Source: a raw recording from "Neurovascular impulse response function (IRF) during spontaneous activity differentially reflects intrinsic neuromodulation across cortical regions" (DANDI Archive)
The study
The authors image the dorsal cortex of awake, head-fixed mice during spontaneous activity, relating population neuronal calcium to haemoglobin changes and to release of norepinephrine or acetylcholine, while tracking arousal.

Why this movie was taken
It is one of many resting-state recordings, collected to compare neuronal and vascular signals across brain states; this excerpt was not chosen for an event. Female Thy1-jRGECO1a mouse with the GRAB-ACh sensor, windows over both hemispheres, anterior up (possibly rotated or mirrored). Left: neuronal calcium (jRGECO1a); middle: acetylcholine (GRAB-ACh); right: total haemoglobin (blood volume, from reflectance; dilating vessels brighten). All show the same field as change from each pixel's clip median, so grey levels are relative. Black to white: calcium -8.9 to +11.3% dF/F, GRAB -4.1 to +4.6% dF/F, haemoglobin -4.0 to +3.6 uM. 181 frames, 0 to 54 s, 0.3 s apart; in the middle and right panels every other frame is interpolated. No stimulus. Pupil 38-44% of eye diameter (recording median 40); whisking and body movement mostly near their medians. Single cells are not resolved; fluorescence was corrected for haemoglobin absorption, but vessel artefacts can remain; motion and bleaching were not corrected. No spatial scale.

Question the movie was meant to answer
How do spontaneous calcium, acetylcholine and blood-volume signals vary over time and across cortex, and does their relationship depend on neuromodulation?

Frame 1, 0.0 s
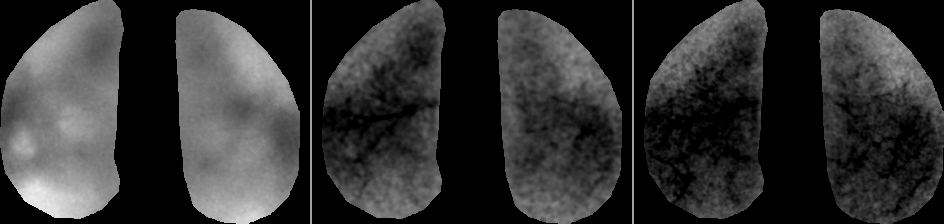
The dorsal cortex of an awake mouse is running here without a stimulus. Thy1-driven jRGECO1a reports calcium mainly in excitatory pyramidal neurons, pooled over many cells and their processes. GRAB-ACh reports acetylcholine, which in cortex comes largely from basal forebrain axons and is known to rise with arousal and movement. Haemoglobin reports blood volume, set by arterioles that normally dilate about a second or more after local activity and can also be steered by neuromodulators. The experiment asks how tightly these three are coupled, and whether neuromodulation changes that coupling.

At this moment the vessels are in a low-volume state: haemoglobin is well below its clip median over central and posterior cortex in both hemispheres, and closer to median only anterolaterally. The GRAB-ACh signal is also mostly below median and lowest in a central band, but it has nearly the haemoglobin pattern, down to a dark branching vessel. Uncorrected absorption would do the opposite and brighten the sensor where blood is scarce, so much of this dip is probably overcorrection rather than low acetylcholine. Neurons are not uniformly quiet. Calcium is raised at the posterior margin on both sides, probably visual cortex, and in two patches of one hemisphere, while lateral areas dip. Blood volume shows no matching posterior rise, perhaps because the vascular response lags or because arousal-linked constriction dominates. One frame cannot separate these.

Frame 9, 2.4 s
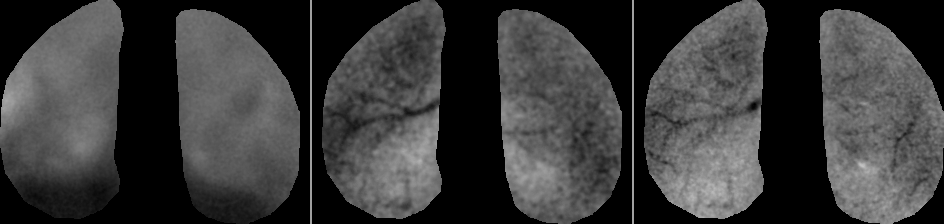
The vessels are refilling while the neurons switch patterns much faster. Blood volume climbs over about 2 s from its low state to near median, most over posterior cortex; the branching vessel and its darker offshoots lag. Such a smooth recovery fits slow changes in arteriolar tone.

Pyramidal-cell calcium instead reorganises between samples, in roughly mirrored patterns: anterolateral cortex is active at 0.3 s while posterior cortex is deeply low, then the posterior margin bursts on both sides at 0.6 s, reaching about 8 to 11% above median. Posterior cortex is active again at 1.5 s and a broad posteromedial zone at 2.1 s, before the posterior margin drops well below median at 2.4 s. This bilateral symmetry suggests callosal or shared subcortical drive. Sampling at 0.3 s is too coarse to establish travelling waves.

The posterior refilling, fastest between 1.2 and 2.4 s, is compatible with a delayed response to the 0.6 and 1.5 s bursts, but relaxation from an earlier constriction would look similar. GRAB-ACh follows haemoglobin almost region by region, rising posteromedially and staying low anteromedially, so overcorrected absorption could produce most of its pattern and regional acetylcholine release cannot be inferred yet.

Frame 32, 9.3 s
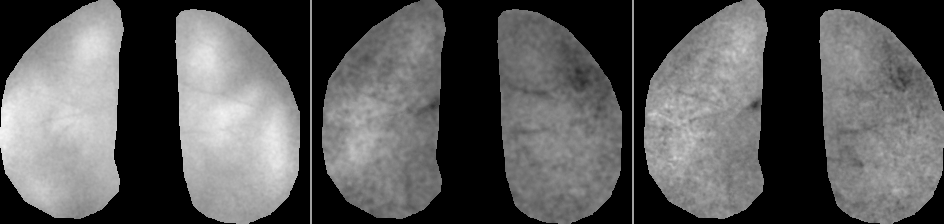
Cortical neurons pass through a run of mirrored regional states and then become active together. Calcium is raised in matching anterolateral patches, probably somatosensory, at 3.6 s, broadly at 4.5 s with a strong lateral focus in one hemisphere, then mainly in anteromedial, probably motor, cortex at 4.8 s. A rounded central-posterior zone is quiet on both sides at 3.0 s and again at 6.9 s. Lateral and anteromedial activity spreads at 8.4 to 8.7 s, anterior cortex dips at 9.0 s, and by 9.3 s calcium is well above median nearly everywhere. Such synchrony suggests shared subcortical drive or a brief state change, though pupil size barely varies here.

Acetylcholine rises broadly around 3.6 s while blood volume falls. This mismatch, present nearly everywhere, favours real release over an absorption error. The branching dip in GRAB-ACh at 6 to 8 s, however, tracks haemoglobin and is probably overcorrection.

Blood volume falls widely by 4.2 to 4.8 s and stays low centrally until about 7.8 s, so the 4.5 s activity brings little central dilation. Recovery begins between 7.8 and 8.4 s, no later than the spreading calcium rise, so it is probably not a delayed response to it; slower vascular tone or earlier regional activity could explain it.

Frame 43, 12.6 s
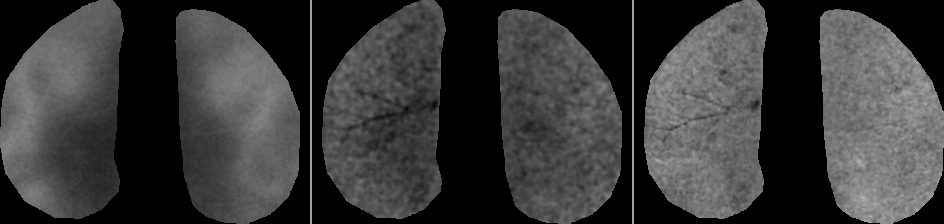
Pial vessels dilate around and just after the cortex-wide neuronal activity, then relax while the neurons move on. Blood volume is already well above median over most of both hemispheres at 9.6 s, only 0.3 s after the 9.3 s burst but about 1 s after activity began spreading at 8.4 to 8.7 s, and it peaks at 10.2 s with branching vessels standing out. Those entering from the lateral side are probably middle cerebral artery branches. The surge fits fast neurovascular coupling added to the recovery already under way, though a shared arousal signal could drive both. Blood volume then fades to slightly below median by 12.0 s and stays close to median at 12.6 s.

Pyramidal-cell calcium has dropped sharply by 9.9 s. It forms compact mirrored patches, probably somatosensory, at 10.8 s as lateral cortex quietens, and rises at the posterior margin at 12.3 s, more in one hemisphere. By 12.6 s posteromedial cortex is low on both sides.

GRAB-ACh shows the same bright vessels between about 10 and 11.4 s, so much of its rise is probably overcorrected absorption. Its fall across all regions by 12.6 s, with haemoglobin near median and some cortex not quiet, is better evidence that acetylcholine has declined broadly.

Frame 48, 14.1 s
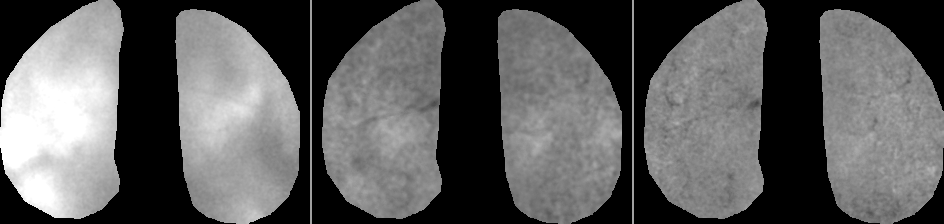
One hemisphere's pyramidal neurons fire a strong burst that the other shares at only about half strength and in different places, loosening the mirrored pattern seen so far. Calcium first rebounds from its posteromedial low by 12.9 s, then shifts between regions: lateral cortex dips on both sides at 13.2 s, posterior cortex of one hemisphere at 13.5 s while paired central patches are active, and most cortex is raised by 13.8 s. At 14.1 s calcium in one hemisphere averages about 8.4% above median and exceeds the display range across central, lateral and posterolateral cortex, with a weaker strip between. The opposite hemisphere averages about 4.5%, highest centrally and along an oblique band, while its posterolateral cortex stays lower. Shared drive therefore sets the timing but not the strength; one-sided input or local recurrent excitation probably contributes.

GRAB-ACh recovers from its broad dip in both hemispheres between 13.2 and 13.8 s. Blood volume stays near median, so acetylcholine has probably returned broadly. The recovery is larger posteriorly, but calcium is rising at the same moment, so that grading may be jRGECO1a light leaking into the green channel. It begins before the large burst, but its bilateral spread argues against it being the sole cause. The lack of vessel dilation is expected so soon after the burst.

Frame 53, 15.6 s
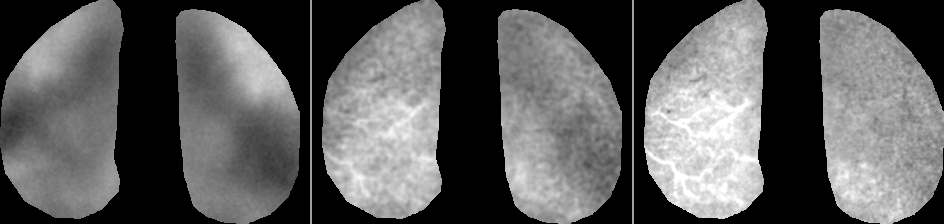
Blood vessels now dilate in the hemisphere whose neurons burst more strongly, and much less in the other. Blood volume there is clearly up by 15.0 s, branching pial vessels stand out by 15.3 s, and by 15.6 s they and the tissue between them are well above median, by nearly 3 uM centrally. The opposite hemisphere gains less than 1 uM there, apart from a posterior rise. A lag of about 1 s and the matching side favour local neurovascular coupling over a shared arousal signal, which also supports that reading of the 9.6 to 10.2 s surge.

The pyramidal neurons move on more quickly. The burst is still strong across the same hemisphere at 14.4 s, in central, lateral and posterior patches, and by 14.7 s it survives only at the posterior margin, which stays raised to 15.0 s. Roughly mirrored patterns then return, ending with active anterolateral and quiet lateral cortex, so interhemispheric balance was lost only briefly.

GRAB-ACh is raised in paired central-posterior patches at 14.4 s, before the vessels dilate, but calcium is high in the same places at the same sample. Leakage of jRGECO1a light into the green channel could explain it, so release is uncertain. The lateral fall in the opposite hemisphere at 15.6 s likewise overlies quiet neurons. The later vessel-shaped rise is probably overcorrected absorption.

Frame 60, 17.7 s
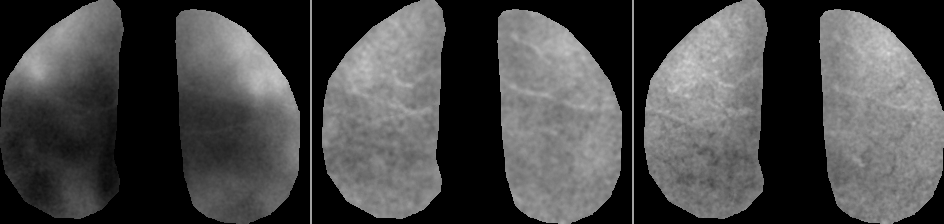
The pyramidal neurons now alternate rapidly between two mirrored territories, both probably somatosensory, while the earlier dilation subsides. Calcium is high anterolaterally at 15.6 s, laterally at 15.9 s, anterolaterally again at 16.8 s, laterally at 17.4 s and anterolaterally at 17.7 s, when central and posterior cortex is deeply low. Both lateral bursts are stronger in the hemisphere that shared the 14.1 s event only weakly, so the two sides share timing but not gain.

In the previously bursting hemisphere, blood volume is still high at 16.2 s, then falls to about median posteriorly by 17.4 s, consistent with a brief hyperaemic response ending. The opposite hemisphere gains an anterolateral rise of about 1.5 uM by 16.2 s, plausibly following the repeated activity there, and a weaker lateral rise of about 1 uM by 16.8 s, a second after its 15.9 s burst. That response is small for one of the strongest lateral bursts so far, so coupling is not simply proportional to a single sample of calcium.

GRAB-ACh stays high across both hemispheres at 16.2 to 16.8 s, about 1% above what the falling blood volume predicts, although most cortex is quiet at 16.8 s. Acetylcholine has probably risen broadly. The extra lateral brightening at 17.4 s copies calcium at the same sample; in a similar microscope, jRGECO1a contributed 3 to 9% of the light excited for the green sensor (PMC11177117), so that part may be crosstalk.

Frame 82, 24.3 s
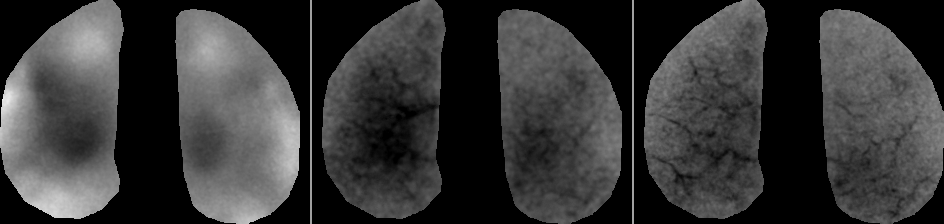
Blood vessels dilate once more and then settle below median while the neurons swing between silence and regional bursts. Posterior calcium rises on both sides at 18.0 s and central cortex stays active at 18.3 s, with a lateral focus on one side; blood volume then climbs by 19.2 s and peaks over central and posterior cortex at 19.8 to 20.4 s, more in that hemisphere. The 1 to 2 s delay is consistent with neurovascular coupling. A posterior-margin burst at 18.9 s is largely one-sided and surrounded by deep quiet, so it can only have added to the rise. Calcium falls deeply at 20.1 and 21.3 s, and by 21.6 s blood volume is below median nearly everywhere, most anterolaterally in one hemisphere. Anterolateral neurons are quiet in many samples on both sides, so withdrawn drive alone does not explain that one-sided constriction. A lateral and central burst at 21.6 s brings little dilation.

Calcium ends in a mirrored state, high anteromedially, laterally and posteriorly around a quiet rounded zone resembling that at 6.9 s.

GRAB-ACh dips broadly at 19.2 s as blood volume rises, then lies about 1% above median posteromedially on both sides at 22.8 s while blood volume is below median. Those opposite directions suggest a brief decline and then posteromedial acetylcholine release, though mild calcium activity may add crosstalk. The final darkening parallels haemoglobin along the vessels, so it is probably mostly overcorrection.

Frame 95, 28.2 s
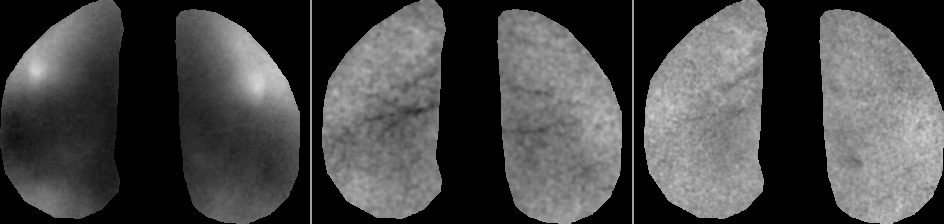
The pyramidal neurons fall into the deepest silence so far and then fire a strong bilateral burst, and blood volume recovers soon afterward. At 24.6 s calcium drops 8 to 9% below median over central cortex in both hemispheres, sparing only a posterior patch. At 24.9 s it is 8 to 9% above median there, probably including somatosensory areas, while the anterolateral rim is much weaker. It collapses by 25.2 s. So large a swing within 0.3 s suggests synchronous silence followed by rebound, as in slow cortical up and down states.

Blood volume rises from 25.2 to 25.8 s, under 1 s after the burst, and by 26.4 s vessels have refilled centrally but not at the posterior margin, a spatial match that favours neurovascular coupling. Blood volume dips again at 27.0 s as central neurons quieten. Calcium then rises almost everywhere at 27.3 s, up to 10% laterally and posteriorly, and blood volume is at or above median across cortex by 28.2 s, again about 1 s later. By 28.2 s neuronal activity is confined to paired anterolateral foci.

GRAB-ACh is low at 24.6 s and back near or just above median by 28.2 s, but it parallels haemoglobin throughout, including along central vessels, so no separate acetylcholine change is evident. The acetylcholine signal was not measured at the instant of the 24.9 s burst, so it cannot test crosstalk there.

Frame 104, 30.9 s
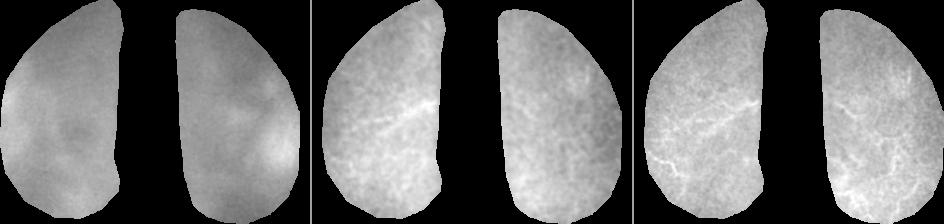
The pyramidal neurons pass through a mirrored sequence of bursts, and blood vessels dilate about 1 to 1.5 s later. By 28.8 s calcium has reversed its pattern, high across central and posterior cortex and low at the anterolateral rim. It peaks at the posterior margin at 29.1 s, more in one hemisphere, then in paired lateral foci at 29.4 s, and is broad again over central and posterior cortex at 29.7 s, before falling below median nearly everywhere by 30.0 s.

Blood volume dips centrally at 28.8 s, begins rising posteriorly by 29.4 to 30.0 s, and by 30.6 s is high over posterior and central cortex with branching pial vessels bright. The timing and posterior bias support neurovascular coupling. Anterolateral vessels are still below median at 30.0 s. The 28.2 s activity there was brief and was followed by quiet at 29.7 s, so a short burst may be too little to dilate them.

GRAB-ACh is slightly raised at 28.8 s as blood volume dips, mostly where calcium is high. It then brightens at the lateral foci at 29.4 s, where calcium is highest at that same sample, so crosstalk may explain the foci and local release is uncertain. The posterior peak at 29.1 s falls between acetylcholine measurements. The later vessel-shaped rise probably includes overcorrection, leaving broad acetylcholine release uncertain.

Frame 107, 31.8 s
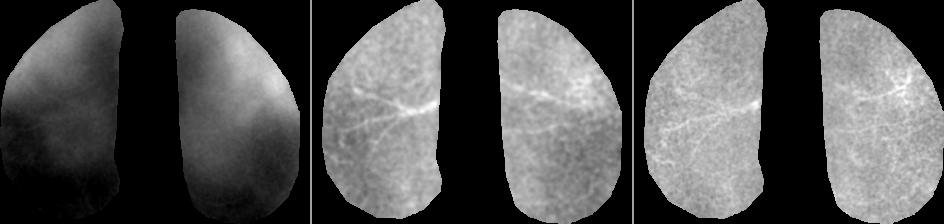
Acetylcholine surges briefly across both hemispheres, most over medial and central-posterior cortex, just as the pyramidal neurons fall quiet. GRAB-ACh exceeds its display range over much of that territory at 31.2 s, reaching about 4 to 4.5% above median, roughly double what the blood volume would predict, and by 31.8 s it is close to the level expected from blood volume again. Central blood volume is steady across the rise and calcium falls below median nearly everywhere, so neither absorption nor jRGECO1a crosstalk explains it well. Coordinated basal forebrain release is likely, although the peak rests on a single measured sample. The 2 s bin containing it has a small body movement, the largest of the clip, which fits a brief arousal. Release here need not excite the neurons visibly beneath it.

After broad activity at 30.9 s, strongest laterally, calcium becomes high anterolaterally by 31.8 s, more in one hemisphere, and very low posteriorly. The posterior dilation relaxes while anterolateral vessels stay bright in that same hemisphere. Their filling is already clear at 31.2 s, too early to be caused by the strong 31.8 s activity; earlier regional firing may contribute. GRAB-ACh's sharp vessel branches at 31.8 s are probably overcorrected absorption.

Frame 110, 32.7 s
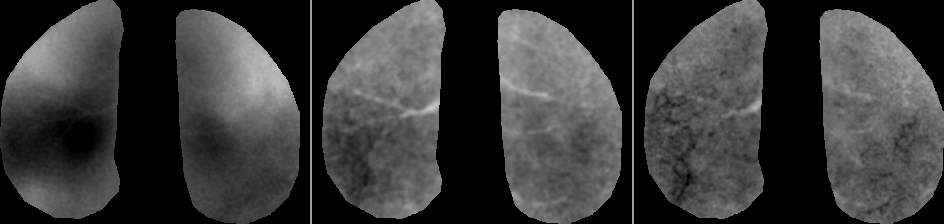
Blood vessels lose their dilation within 0.9 s, most over lateral and posterolateral cortex of one hemisphere. Sharp branches there drop below median by 32.4 s and appear darker by 32.7 s, while the trunk near the midline stays bright. The lateral branches are probably arteries constricting early, and the trunk, which runs toward the midline, is probably a slower-emptying vein draining to the sagittal sinus. The fall follows posterior neuronal silence from 31.8 s, deepest on that side, so withdrawal of local drive is plausible. A milder posterolateral fall appears opposite, after posterolateral silence there. Natural relaxation of the earlier dilation could also contribute.

Pyramidal neurons remain active anterolaterally, apart from a one-sided lateral shift at 32.4 s. By 32.7 s the mirrored, rounded central-posterior quiet zone returns, while posterior-margin calcium has only partly recovered.

GRAB-ACh darkens posterolaterally alongside haemoglobin, consistent with overcorrection. It was already lower there than elsewhere at 31.8 s, before blood volume fell, but calcium was deeply low in the same place at that sample, so crosstalk is enough to explain the difference and an acetylcholine decline is not needed.

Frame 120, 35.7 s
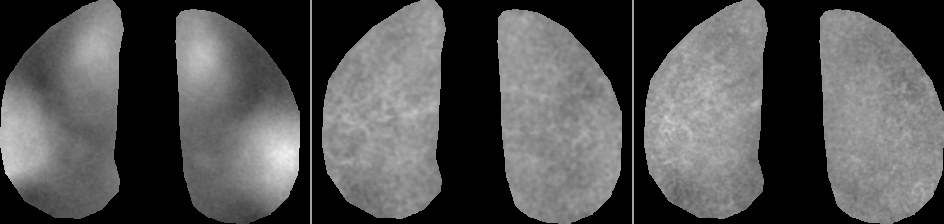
Blood vessels reach a deep low-volume state, then refill after neurons in the same territory become active again. Blood volume plunges over central and posterior cortex by 33.0 s and stays there to 33.6 s, more in the hemisphere with the deeper neuronal silence at 32.7 s. Posterior calcium rebounds at 33.3 s and broad central-posterior activity holds from 33.9 to 34.2 s. Refilling starts between 33.6 and 34.2 s, and most tissue is slightly above median by 35.1 s. This timing favours neurovascular coupling, with slower tone possibly contributing. The trunk near the midline is still bright at 33.3 s while tissue empties, and still dark at 34.8 s as tissue refills, supporting a slowly draining vein.

Pyramidal neurons fall quiet posteromedially at 35.1 s as one lateral focus appears. At 35.4 s calcium is low across nearly all of both hemispheres, deepest anteriorly and laterally, and 0.3 s later lateral and anteromedial foci are active on both sides, probably linked somatosensory and motor areas emerging together from the silence.

GRAB-ACh largely mirrors haemoglobin, even along the trunk, so overcorrection is likely. At 34.8 s its anterior and central deficit exceeds the haemoglobin deficit, leaving a modest acetylcholine decline possible.

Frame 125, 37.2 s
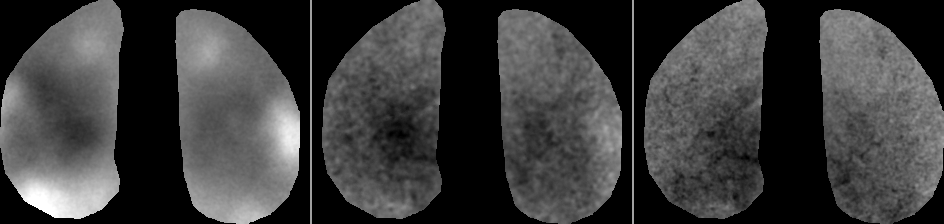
The pyramidal neurons fall nearly silent across both hemispheres, then restart in different places on the two sides. One lateral focus fades first, while the other and the anteromedial pair last to 36.0 s; by 36.3 s only anterolateral cortex is near median. The rounded central-posterior quiet zone is clear again at 36.9 s, deeper in one hemisphere. By 37.2 s that side bursts at the posterior margin, probably visual cortex, while the other bursts mainly laterally, so coordination is again only partial.

Blood volume falls over posterior and medial cortex by 36.6 s, more on the deeper-silence side, and is lower still by 37.2 s. The first part is early for an effect of the 36.3 s silence but fits the quiet at 35.1 to 35.4 s. The midline trunk again empties late, supporting a vein. The brief lateral foci produce no strong dilation.

Acetylcholine rises broadly at 36.0 s, by about 1% beyond what blood volume predicts and with most cortex quiet; the pupil is near its largest for the clip, about 44%, so a mild rise in arousal is possible. It then falls. By 37.2 s GRAB-ACh is lowest over the neuronal quiet zone and relatively bright at the posterior and lateral bursts. That resemblance to calcium at the same sample, on top of the low blood volume, points to crosstalk and overcorrection, so no regional acetylcholine decline can be claimed.

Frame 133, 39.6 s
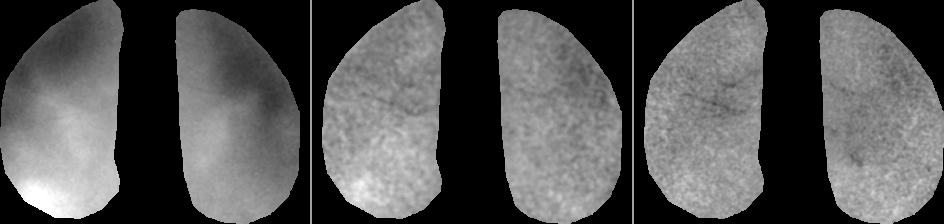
Pyramidal neurons alternate between quiet and near-global activity while blood vessels refill in steps. Calcium is low across central-posterior cortex on both sides at 37.5 s, deeper in one hemisphere, recovers broadly by 38.1 s, and after a patchy posteromedial dip becomes active nearly everywhere at 38.7 s. It drops again over central and posteromedial cortex at 39.0 s. By 39.3 s activity occupies mirrored anteromedial foci and mainly one lateral area, then shifts posteriorly at 39.6 s as anterolateral cortex quietens on both sides.

Blood volume is still about 2.5 uM below median in the deepest central-posterior territory at 37.8 s, halves that deficit by 38.4 s and is near median by 39.0 s. Refilling begins before the 38.7 s activity but follows the 37.2 s posterior burst and spans the 38.1 s recovery, so neurovascular coupling is plausible; its spread beyond the posterior margin suggests slower tone too. Central branches stay dark as tissue refills, as veins would.

GRAB-ACh is still low posteromedially at 38.4 s and above median there by 39.6 s, a larger swing than in blood volume. The low overlies quiet neurons and the later rise, with its posterolateral focus, overlies active ones at the same samples. Crosstalk added to overcorrection could account for most of this, so a real dip and return in acetylcholine is possible but not established.

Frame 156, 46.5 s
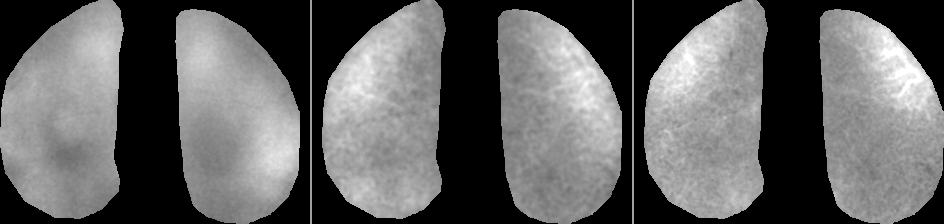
Blood vessels dilate over anterolateral cortex on both sides while pyramidal neurons there stay active, the clearest spatial match so far for local neurovascular coupling. Anterolateral calcium rises at 43.8 s and stays high through 46.2 s, with central cortex deeply silent at 44.1 s. Anterolateral blood volume goes from 1.4 uM below median at 43.8 s to 1 to 2 uM above by 45.0 s and keeps climbing, and branching vessels, probably middle cerebral artery branches, are bright at 46.5 s. The weak anterolateral response after the brief 28.2 s burst contrasts with this one, so lasting activity may matter more than a single peak.

Posterior cortex also couples. Strong posterior activity at 41.1 to 41.7 s, more in one hemisphere, precedes a posterior rise in blood volume at 42.6 s, and the posterolateral burst of 42.9 to 43.8 s precedes a modest rise at 44.4 s. Anterolateral neurons are quiet in most samples from 39.6 to 41.7 s, and anterolateral blood volume is below median by 42.0 s, consistent with withdrawn drive.

GRAB-ACh is low across both hemispheres at 40.8 s, about 1% below what a slightly raised blood volume predicts and with central-posterior neurons active, so acetylcholine probably declined. Its posterolateral brightening at 43.2 s copies calcium and may be crosstalk. Its later anterolateral rise copies the vessels and is probably largely overcorrection.

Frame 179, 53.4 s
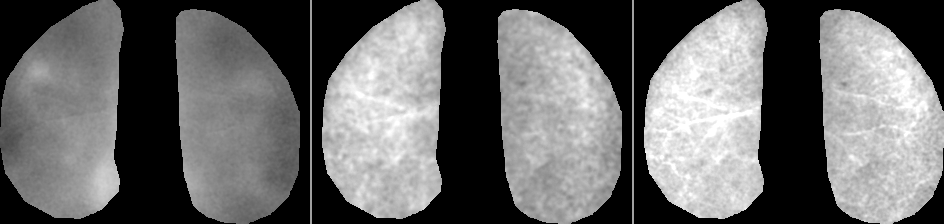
Pyramidal neurons alternate between silence and synchronous bursts, and blood vessels dilate three times, each time about a second or less after widespread activity. Calcium is high over lateral, central and posterior cortex at 46.8 to 47.1 s, then collapses at 47.4 s; blood volume spreads from its anterolateral high to nearly the whole cortex by 48.0 s, approaching 3 uM above median in one hemisphere. After lateral activity at 48.9 s, calcium falls by 49.8 s, deepest anterolaterally, with weak anteromedial and lateral foci spared, probably linked motor and somatosensory areas. Blood volume relaxes by 50.4 s, reaching or passing below median anterolaterally in one hemisphere, consistent with withdrawn drive.

The spared territories are active at 50.1 to 50.4 s and burst strongly at 51.0 s, together with anterolateral cortex. Blood volume rises to its next peak at 51.6 s, highest anteriorly and laterally, and has fallen back by 52.2 s, most in central-posterior cortex. Calcium then rises nearly everywhere at 52.5 to 52.8 s, and blood volume is high across both hemispheres by 53.4 s, more in one, as expected from neurovascular coupling.

GRAB-ACh copies the lateral calcium foci at 49.8 and 51.0 s without matching haemoglobin. Local release cannot be excluded, but crosstalk is the simpler explanation. Its final vessel-shaped rise probably includes overcorrection, leaving broad acetylcholine release uncertain.

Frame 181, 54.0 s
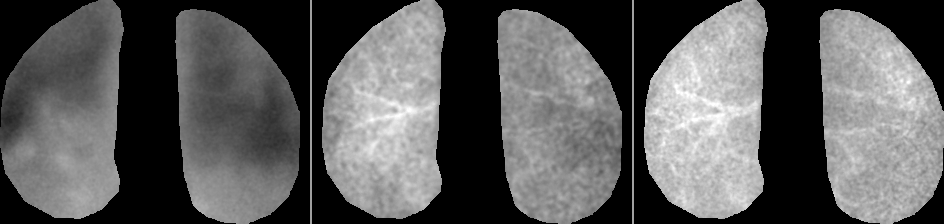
Blood vessels begin to relax from their widespread dilation while pyramidal neurons move from foci into an anterior and lateral silence. Between 53.4 and 54.0 s, blood volume subsides toward median over both hemispheres, though the midline branches stay bright, as slowly draining veins would. The drop comes too early to result from the 54.0 s silence, so the earlier dilation is probably just ending.

Calcium is raised in one hemisphere's posteromedial corner and an anterolateral focus at 53.4 s. A matching anterolateral focus peaks in the other hemisphere at 53.7 s, as the first side's activity becomes broader and more central. By 54.0 s both sides are quiet anteriorly and laterally, with posterior cortex spared, so the two sides share the transition but not its exact timing or extent.

GRAB-ACh dims posterolaterally in one hemisphere, partly over the neuronal quiet zone and without a comparable local haemoglobin loss. Acetylcholine may have declined there, but crosstalk remains possible; its persistent vessel branches again suggest overcorrection.

